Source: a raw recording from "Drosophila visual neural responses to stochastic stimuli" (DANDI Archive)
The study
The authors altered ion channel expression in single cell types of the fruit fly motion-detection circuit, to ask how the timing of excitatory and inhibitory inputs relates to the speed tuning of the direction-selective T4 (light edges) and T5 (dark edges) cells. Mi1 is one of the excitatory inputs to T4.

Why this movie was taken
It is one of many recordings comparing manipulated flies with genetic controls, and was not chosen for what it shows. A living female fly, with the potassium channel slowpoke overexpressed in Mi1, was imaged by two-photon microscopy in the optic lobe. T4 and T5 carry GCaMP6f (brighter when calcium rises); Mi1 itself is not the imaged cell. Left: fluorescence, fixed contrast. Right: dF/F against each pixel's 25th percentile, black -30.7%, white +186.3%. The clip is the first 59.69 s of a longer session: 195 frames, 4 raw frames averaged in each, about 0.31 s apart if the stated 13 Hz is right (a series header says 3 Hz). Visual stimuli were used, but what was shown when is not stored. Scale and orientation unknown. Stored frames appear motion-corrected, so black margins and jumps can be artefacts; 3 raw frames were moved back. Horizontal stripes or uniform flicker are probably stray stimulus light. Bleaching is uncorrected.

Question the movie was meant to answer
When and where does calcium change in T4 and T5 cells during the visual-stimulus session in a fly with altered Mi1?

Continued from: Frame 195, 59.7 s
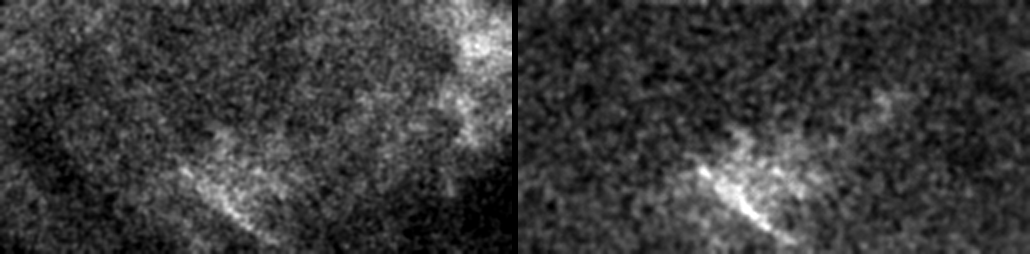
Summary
T4 and T5 compare inputs from neighbouring points in visual space, depolarise to motion in their preferred direction and admit calcium, which GCaMP6f reports. Mi1 excites T4; extra Slowpoke there probably shortens or weakens that drive. For most of the minute the imaged neurites stayed near rest, apart from a weak diffuse rise at 0.6 s. Waves of activity then crossed the tissue. From 11.4 to about 14.2 s a compact group near the margin fired, and activity moved deeper while a strip advanced along the margin. A weaker wave took the same general course at 23.4–24.9 s. From 32.9 to 35.4 s a strong wave ran the opposite way, from the far side to the margin and toward the dense border. Marginal strands came at 44.0–44.6 s and a wave toward the margin at 46.5–47.1 s. At 59.4 s the first wave's opening repeated in the same places. The dense border moved little during most of this, and five other flies responded at similar times, so these are very probably visual responses. Movement added a jolt at 12.9 s and unsteadiness after 48 s.

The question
This movie answers much of when and where. Calcium rose at about 11.4–14.2, 23.4–24.9, 32.9–35.4, 44.0–47.1 and from 59.4 s, along the tissue margin and in compact structures deeper in the dim tissue, at successive sites. Shared timing with other flies, controls included, and the repeat after 48 s support visual drive, although no stimulus record is stored. T4 and T5 are not labelled separately. Slow brightening outside the tissue accompanies the strong waves and darkening follows those near 24 and 47 s, so light edges and T4, then dark edges and T5, are plausible but unproven. Flies with extra Slowpoke in Mi1 still respond. One movie cannot show whether speed tuning or timing has changed.

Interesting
1. The strong waves starting at 11.4 and 32.9 s travel in opposite directions through overlapping neurites. Different subtypes, in different lobula plate layers, may answer each direction. Confidence is moderate; direction maps from edges moving in four directions would test this.

2. The patch and strand of 11.4–11.7 s return at 59.4–59.7 s in the same order. A repeating stimulus cycle would explain this, and I favour it strongly; stimulus timestamps would settle it.

3. Most bright sites keep about half their dF/F after one frame, but the deep structure at 34.8 s keeps only about an eighth. A small shift of the tissue, or a longer true frame interval if the 3 Hz header were right, could explain that. Confidence is low; acquisition timestamps and a calcium-insensitive marker would test it.

